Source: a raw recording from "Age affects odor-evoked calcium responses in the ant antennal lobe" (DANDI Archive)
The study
The authors image odour-evoked calcium in the antennal lobe of living clonal raider ants (Ooceraea biroi) about two weeks old (nurse-like) or two months old (forager-like), to ask whether odour coding differs with age. Ants received five general odorants, two alarm pheromones or paraffin oil solvent; odours were at 3% or 48%.

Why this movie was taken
It is one recording of that collection, not selected for what it shows. A 60-day-old clonal line B worker received 48% ethanol, a general odorant, triggered from 2.4 to 7.4 s. GCaMP6s, in Orco-positive olfactory sensory neurons, reports calcium in their axons in the glomeruli. Right antennal lobe; up is lateral, right anterior, though the picture may be rotated or mirrored. Two-photon, 40 volumes 1.21 s apart, 0 to 47.18 s; 0.385 µm pixels. Top row: mean of 4 planes 25-70 µm deep; bottom: 4 planes 85-130 µm; other depths are missed. Left: fluorescence, contrast set per row. Right: dF/F against the first 3 volumes (dark grey no change, brighter a rise, black a fall). Planes were aligned in x and y only; depth shifts can cause flicker or mottling, and bleaching slow dimming.

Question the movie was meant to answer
Does fluorescence in the antennal lobe change around the ethanol stimulus, and if so where, when and in which direction?

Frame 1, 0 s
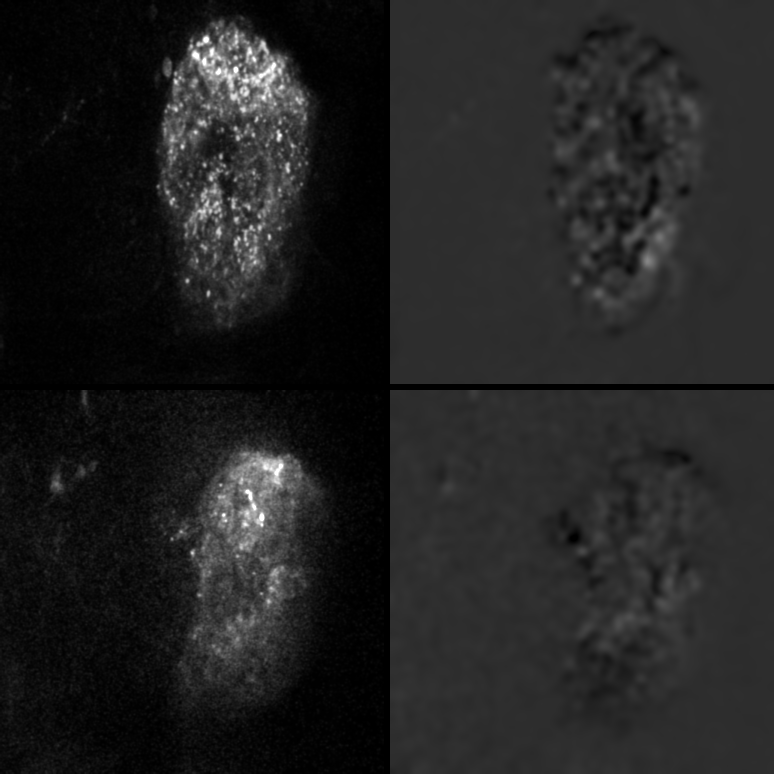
The antennal lobe is the ant's first olfactory relay, and here it is at rest, before ethanol arrives. Olfactory sensory neurons in the antenna carry odorant receptors paired with the co-receptor Orco. From work in insects generally, neurons sharing a receptor send their axons to the same glomerulus, and clonal raider ants have roughly 500 glomeruli. When an odorant opens the receptor channels, spikes travel to the axon terminals, calcium enters, and transmitter is released onto projection and local neurons, which are unlabelled here. GCaMP6s therefore reports the input to the lobe, and ethanol at 48% will test which glomeruli receive it.

Resting GCaMP6s outlines the packed axon terminals as an elongated lobe. The superficial planes are full of bright puncta, probably axon swellings or sensor aggregates, densest toward the presumed lateral end; the deeper planes are dimmer and more diffuse, with a few bright clumps and rounded territories that could be glomeruli.

The dF/F map is a mottle of small rises and falls, with a slightly brighter patch along the presumed anterior-medial edge of the superficial lobe. This volume belongs to its own baseline and odour is still seconds away, so slight tissue movement in depth or spontaneous activity is likelier than an odour response.

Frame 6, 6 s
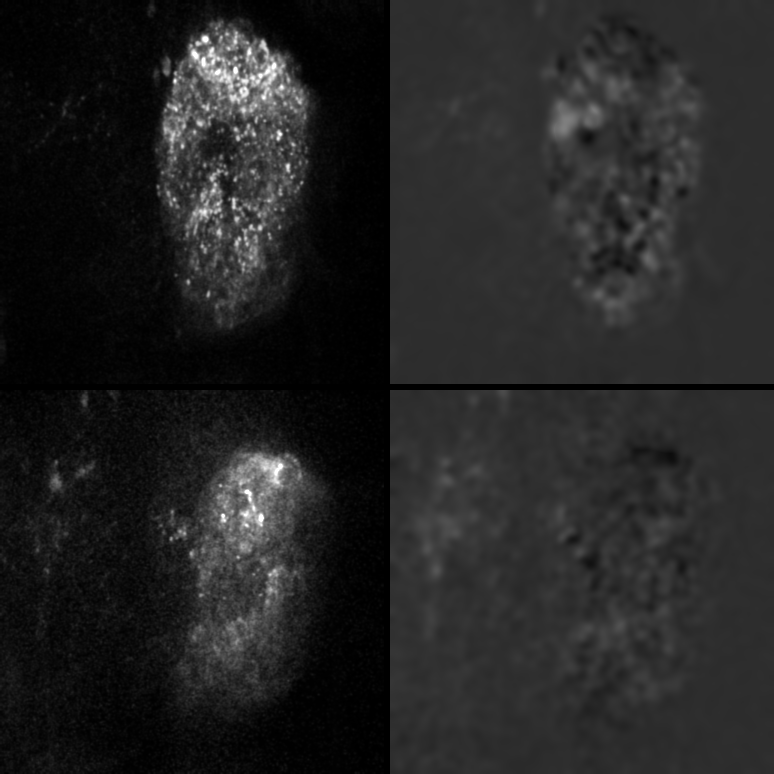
Sensory axons in one small territory now take up calcium, probably in response to ethanol. A compact patch at the presumed posterior edge of the superficial lobe, in its lateral half, is absent at 4 s, about 20% above baseline at 5 s and 30% at 6 s, with a smaller rise just beside it. This would fit input to one or a few neighbouring glomeruli, whose receptors respond to ethanol while most others do not. The lag of roughly 1-2.5 s after the trigger probably combines odour travel with slow GCaMP6s kinetics and volume sampling.

The rest of the superficial lobe shows only fine mottling with a mean rise of about 5%, and the deeper planes no distinct patch. Fine processes deep and posterior to the lobe also brighten from about 4 s and stand out roughly twice as strongly by 5 s, while another fibre beside them does not. The lobe keeps its texture meanwhile, so a depth shift explains this poorly. Calcium may be rising in labelled processes outside the lobe, since they brighten at the same moment in a second ethanol trial from this ant, but their cell type is unknown and odour-locked movement is not excluded. The initial anterior-medial patch darkened by 1 s, which supports reading it as baseline fluctuation.

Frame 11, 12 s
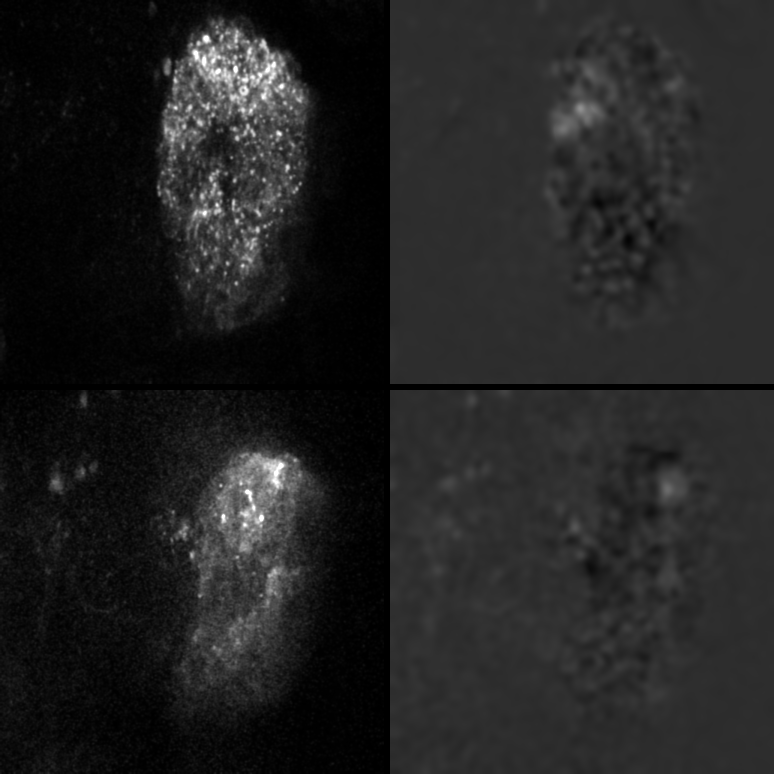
The sensory axons of the posterior-lateral superficial territory keep their calcium raised through odour offset, which strengthens the case for a real ethanol response. The patch rises to about 48% at 8 s, just after the trigger closed, then falls to about 29% by 12 s, nearly 5 s after it closed. It stays in place through the strong mottling at 8 s and is far above any similar area elsewhere in the lobe, so movement explains it poorly. Its two parts have merged into one band, perhaps adjoining glomeruli. Lingering odour, continued firing and slow GCaMP6s decay could all prolong the signal. The processes posterior to the lobe fade over the same seconds, as a calcium signal driven by the odour might.

A second, rounded, glomerulus-sized rise emerges in the deeper planes near the presumed anterior-lateral edge, about 14% at 11 s and 19% at 12 s. So late a start could mean a delayed or offset response, spontaneous activity or a depth shift; later volumes must decide. The medial-tip rise came and went, so it was probably flicker. The medial half of the superficial lobe looks mottled darker but averages only about 2% below baseline, more likely from bleaching or movement than inhibition.

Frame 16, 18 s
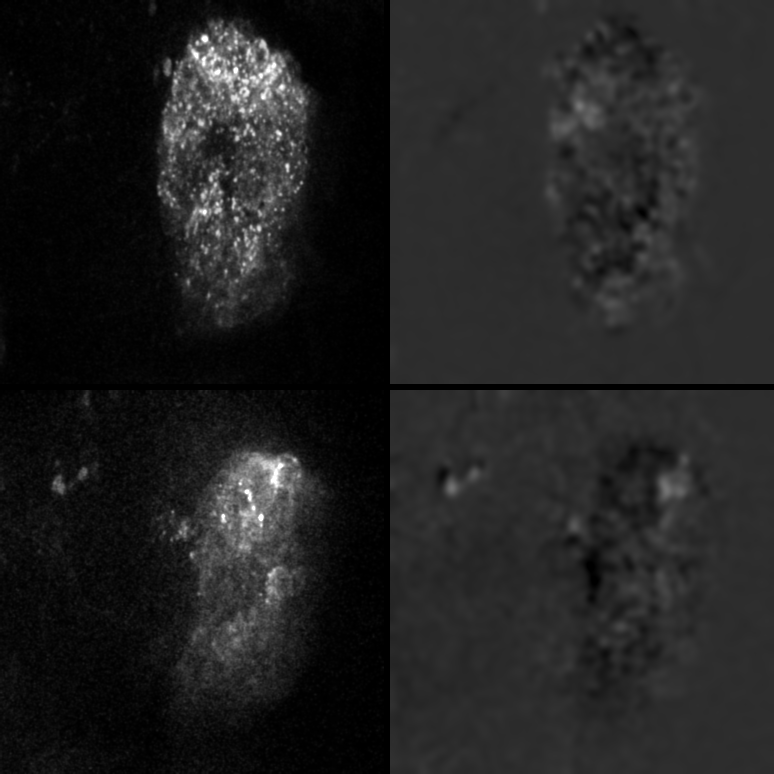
The sensory axons of the posterior-lateral superficial territory are slowly clearing their calcium. The dF/F patch weakens through 13-18 s but is still visible about 11 s after the trigger closed. GCaMP6s usually decays within a few seconds, so lingering ethanol or continued low-rate firing probably adds to this tail.

The deep anterior-lateral territory keeps its rise in every volume from 12 to 18 s, so it is not single-volume flicker. Its onset after odour offset still leaves open a delayed input, spontaneous activity or a lasting change in depth. Movement has grown more plausible: by 18 s rounded outlines near this spot and farther medially look sharper, and clumps outside the lobe show paired rises and falls, the mark of displacement.

The medial tip of the superficial lobe brightens at 13, 15, 17 and 18 s but weakens at 16 s, so it is more likely motion than odour input. Scattered falls elsewhere, including the deep posterior edge, give no clear sign of inhibition.

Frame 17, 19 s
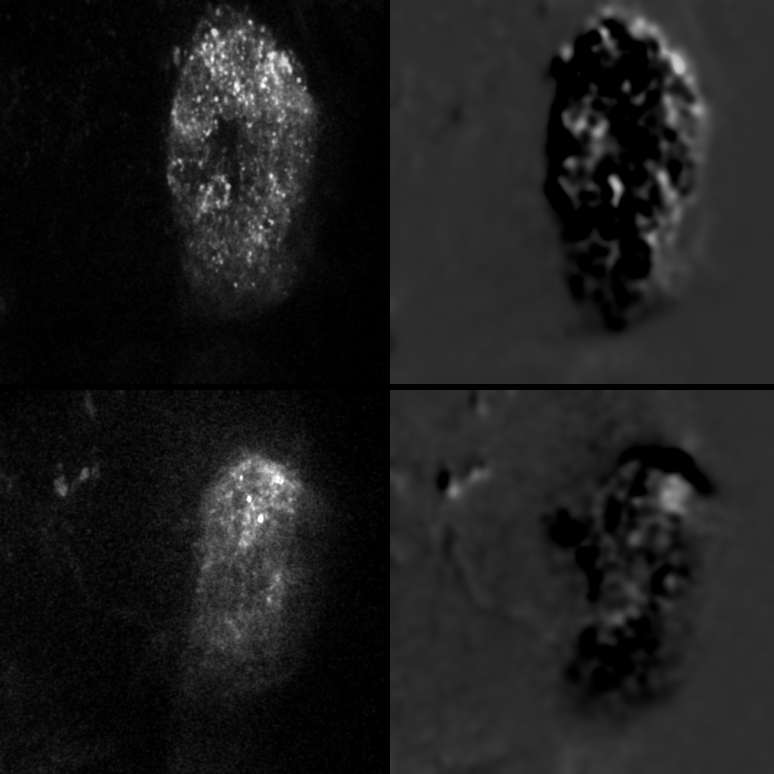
The ant's brain has moved abruptly within a single volume, probably because muscles in the head or gut contracted or haemolymph pressure changed, so the widespread dF/F falls should not be read as sensory axons being silenced. The superficial lobe shifts toward its lateral and anterior sides, leaving dark along the posterior edge and brightness along the anterior-lateral rim. Its puncta are rearranged, the unlabelled gap in its middle looks larger, and a ring of terminals stands out beside it. The deep lobe instead darkens along its lateral edge and loses the rounded outlines seen at 18 s. Such different changes at the two depths suggest that the tissue tilted or moved in depth, bringing other glomeruli into the planes.

Bright fragments remain near the posterior-lateral ethanol territory, but its calcium decay cannot be followed through this volume. The deep anterior-lateral rise persists, though beside a displaced edge it is no stronger evidence of odour input. Whether both return once the brain settles will be more informative.

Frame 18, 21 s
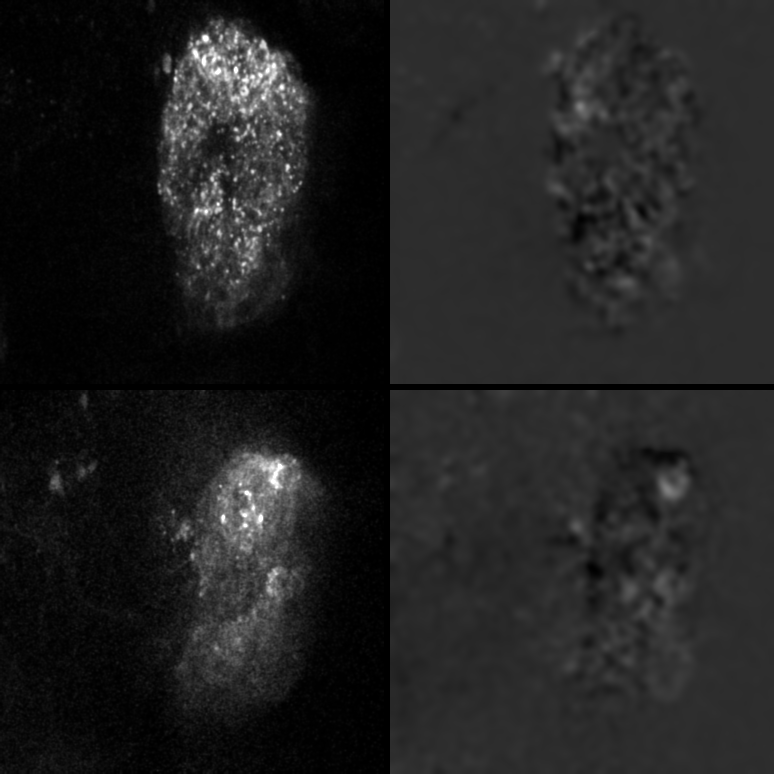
The brain has sprung back close to its earlier position within one volume, so the movement was brief and reversible. The superficial puncta, central gap and rounded deep outlines have largely returned, and nearly all of the widespread dF/F falls have gone with them. This supports displacement rather than silencing of sensory axons.

The posterior-lateral superficial territory is again brighter than its surroundings, by about 14% when no comparable area of the superficial lobe exceeds 7%, about 13 s after the trigger closed. Its return in the same place, a little weaker than at 18 s, fits a slowly clearing ethanol response, although residual misalignment could contribute.

The deep anterior-lateral rise also survives and now looks like a ring around a bright clump of terminals, about the size of a glomerulus. That could be calcium in one glomerulus's axons, but the dark rim beside it and other weak rises along the anterior side, where outlines look sharper than at 19 s, suggest that a small depth offset remains. Its late onset still makes it a doubtful odour response.

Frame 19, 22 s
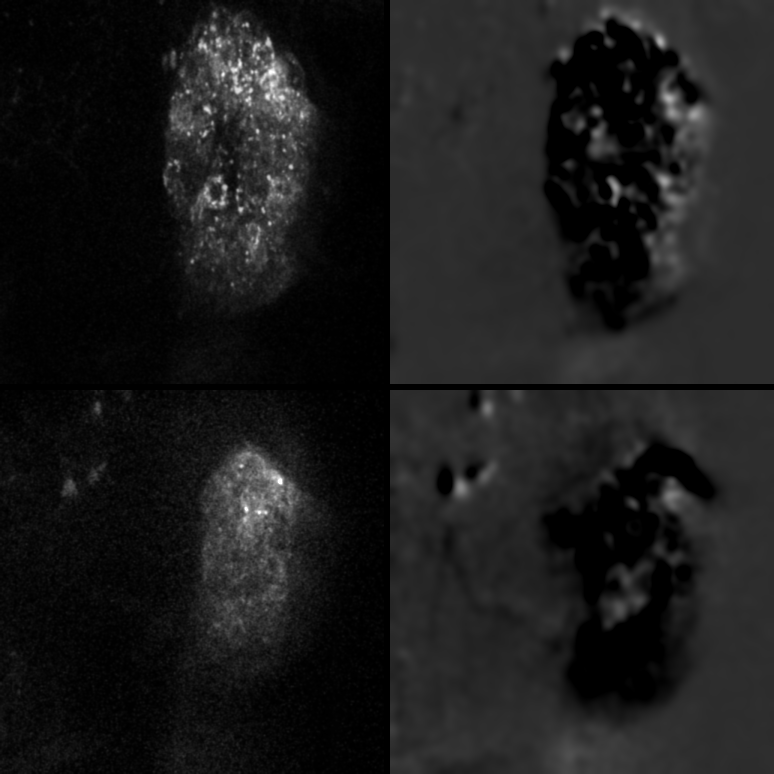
The ant's brain has moved again, within one volume and only about 2.4 s after the displacement at 19 s. A second pulse suggests recurring muscle contraction or haemolymph pressure changes, though the cause is not visible. Rings of terminals, probably the rims of individual glomeruli, stand out beside the central gap and at the posterior edge of the superficial lobe, while the deep lobe narrows and loses most of its bright clumps and medial part. The planes are probably cutting through a different depth. Clumps outside the lobe shift anteriorly and medially, leaving paired rises and falls, whereas the superficial lobe shifts laterally, which fits tilt or deformation.

The near-total dF/F fall is therefore not evidence of silenced sensory axons. Neither the ethanol territory's decay nor the deep anterior-lateral rise can be judged here: the latter's bright clump has shrunk, and its remaining rise borders a dark displacement edge.

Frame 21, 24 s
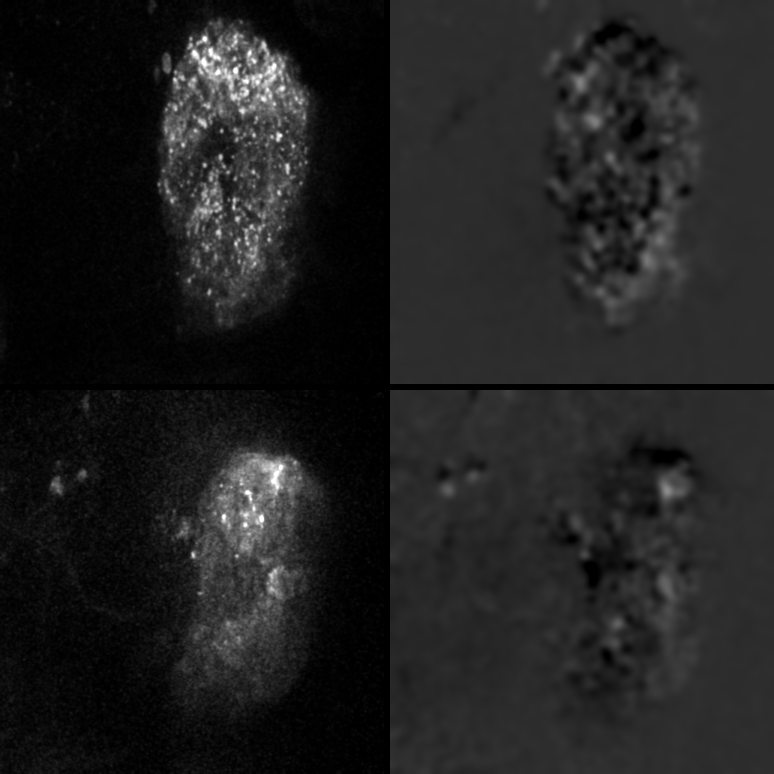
The ant's brain returns close to its earlier position by 24 s, so this second displacement was also reversible, although it lasted longer than the first. At 23 s the deep planes have largely regained their bright terminal clumps and rounded outlines, while the superficial planes remain displaced. The brain may have moved back partway through that volume, between sampling of the two depths, so depth differences need not always mean tilt or deformation. The near-total dF/F falls vanish with the return, again arguing against silenced sensory axons.

The posterior-lateral superficial territory again holds small rises, nearly 17 s after the trigger closed. Lingering calcium is possible, but similar rises along the anterior-medial edge and medial tip make residual misalignment as likely. The deep anterior-lateral rise returns beside a dark lateral rim, and a glomerulus-sized ring farther medially is also slightly raised. That pairing fits a lasting shift in position better than a late ethanol response.

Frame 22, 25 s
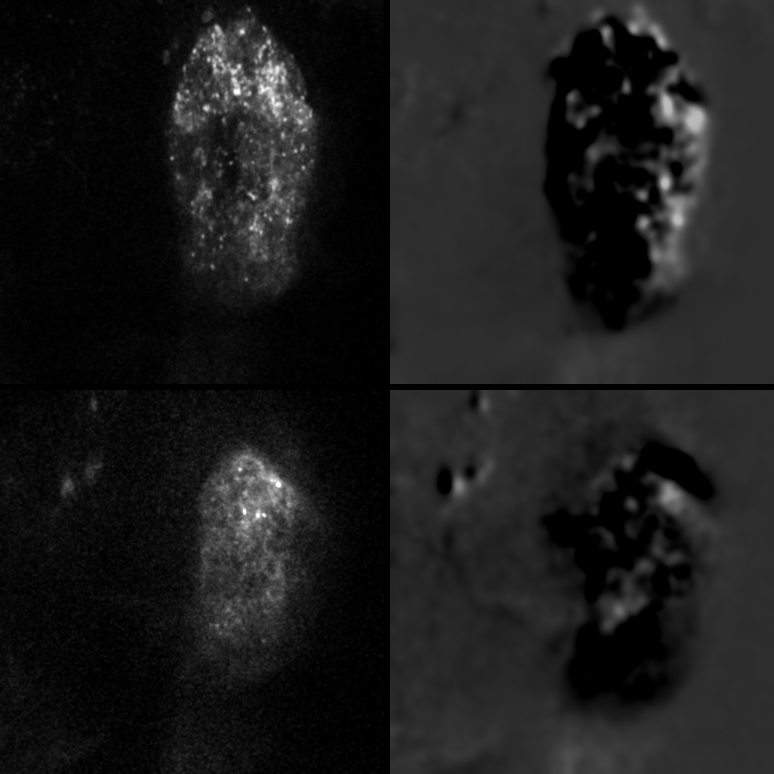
The ant's brain lurches a third time, within one volume and about 3.6 s after the second displacement began, so the tissue is being pushed repeatedly. Recurring contractions of head or gut muscles, or haemolymph pressure pulses, could do this, but three events sampled every 1.21 s cannot establish a rhythm.

The superficial lobe again shifts laterally and anteriorly, its medial tip drawn in, leaving a dark posterior border beside bright spots along the anterior edge. The deep lobe narrows and loses its glomerulus-sized ring, several bright terminal clumps and much of its medial part, while clumps outside it move anteriorly. A faint glow appears medial to the lobe at both depths, probably other tissue brought into view.

The widespread dF/F falls therefore do not show silenced sensory axons, nor the anterior rises late ethanol input. Rises along that anterior-medial edge were already present at 24 s, which strengthens their reading as misalignment. The ethanol territory's tail cannot be judged here.

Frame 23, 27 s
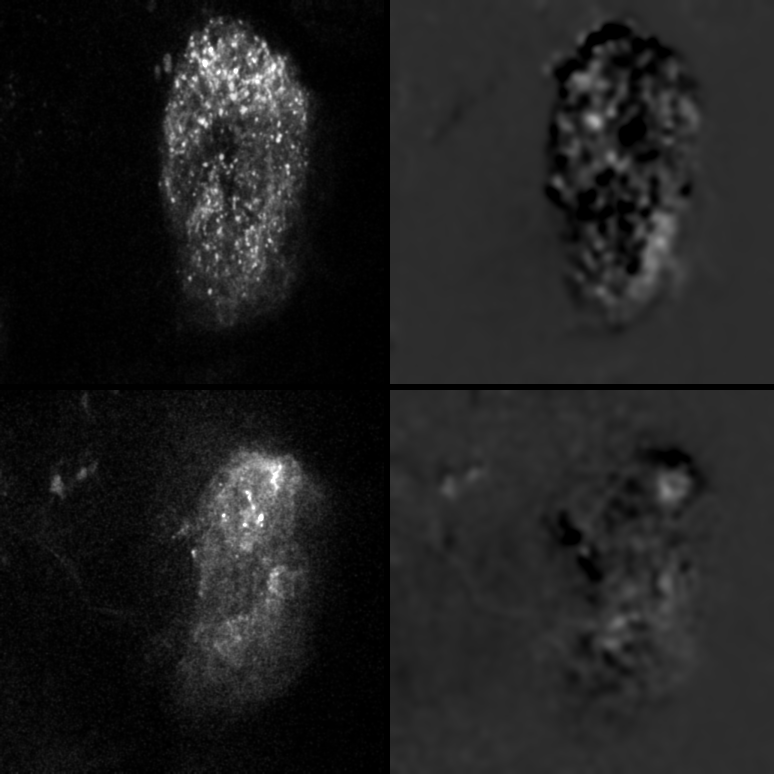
The ant's brain springs back within one volume, so the third displacement was as brief and reversible as the first. The superficial lobe regains its full length and its medial tip, while the deep lobe recovers its bright terminal clumps and glomerulus-sized ring. The near-total dF/F falls shrink to a mottle and the glow medial to the lobe disappears, which supports displacement over silenced axons.

The return is incomplete. A dark rim caps the lateral end at both depths, a smooth raised band runs along the superficial anterior-medial edge, and the clumps and fine processes outside the lobe look slightly brighter than at baseline. These probably reflect a small remaining offset, since the band was also present at 24 and 25 s.

Sensory axons in the posterior-lateral ethanol territory show only small rises amid equal mottling, about 19 s after the trigger closed, so a lingering response can no longer be distinguished. The deep anterior-lateral rise returns as a ring-like patch, again beside a dark rim, and remains doubtful as odour input.

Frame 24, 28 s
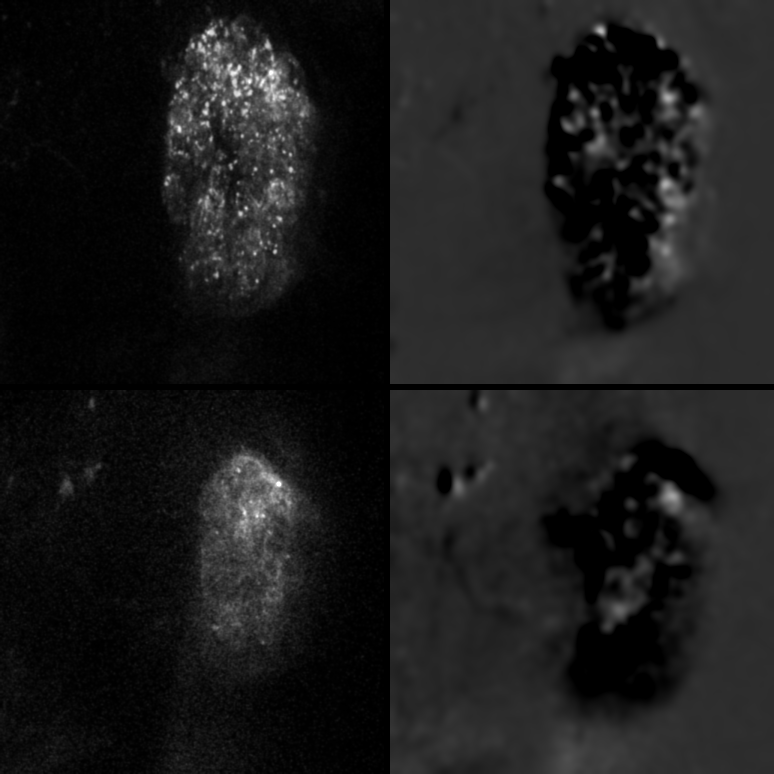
The ant's brain is displaced a fourth time, again within one volume and only about 2.4 s after the third displacement began. The onsets are now about 2.4, 3.6 and 2.4 s apart, compatible with a roughly 3 s rhythm given the coarse sampling, though still too few to prove one. Repeated muscle contraction or haemolymph pumping remains probable.

The tissue returns to much the same displaced state: the deep lobe narrows and loses its glomerulus-sized ring, bright terminal clumps and medial part, while clumps outside it move anteriorly, leaving paired falls and rises. The glow medial to the lobe also returns. This repeatability suggests one recurring push, and argues against silenced sensory axons as the cause of the widespread dF/F falls.

The deep anterior-lateral rise has shrunk to a spot beside a wider dark rim, and new rises dot the superficial anterior side. Neither is convincing odour input, and the ethanol territory cannot be judged here.

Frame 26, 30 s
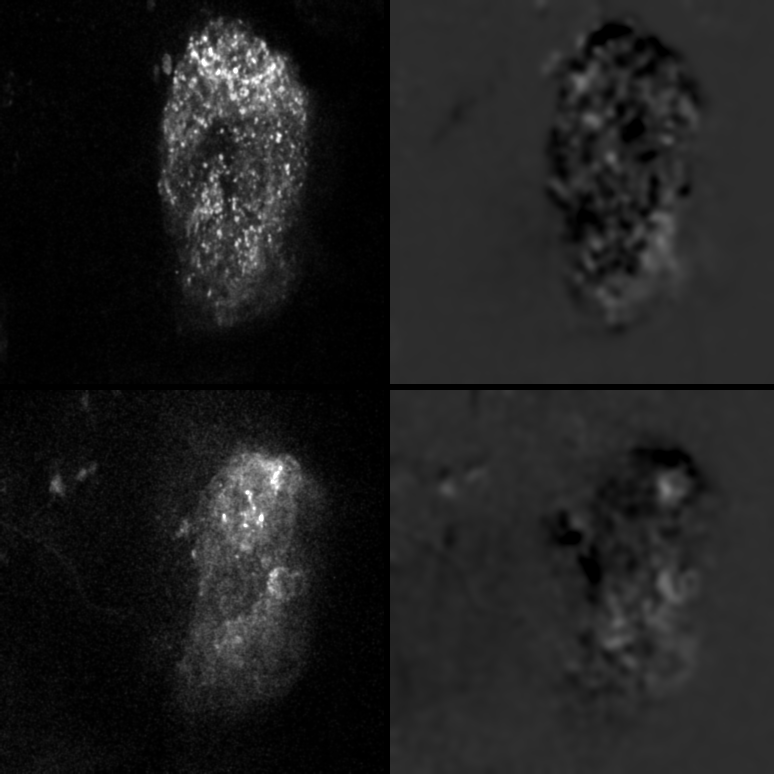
The ant's brain returns from its fourth displacement by 30 s, in the same two-step way as after the second. At 29 s the deep planes have already regained most of their bright terminal clumps and medial tissue, while the superficial lobe is still pushed anteriorly, with falls along its posterior side and rises along its anterior edge. The brain probably moved back between sampling of the two depths, so this need not mean they moved independently. By 30 s the superficial falls shrink to a mottle, again favouring displacement over silenced sensory axons.

The lobe does not fully realign: the lateral dark rim and anterior-medial raised band remain, and small bodies beside the posterior-lateral edge are now clearer. Weak rises near the ethanol territory, almost 23 s after the trigger closed, therefore cannot be called lingering calcium. The deep anterior-lateral rise and the raised, glomerulus-sized ring farther medially both return with the tissue, so a lasting positional offset remains likelier than late odour input.

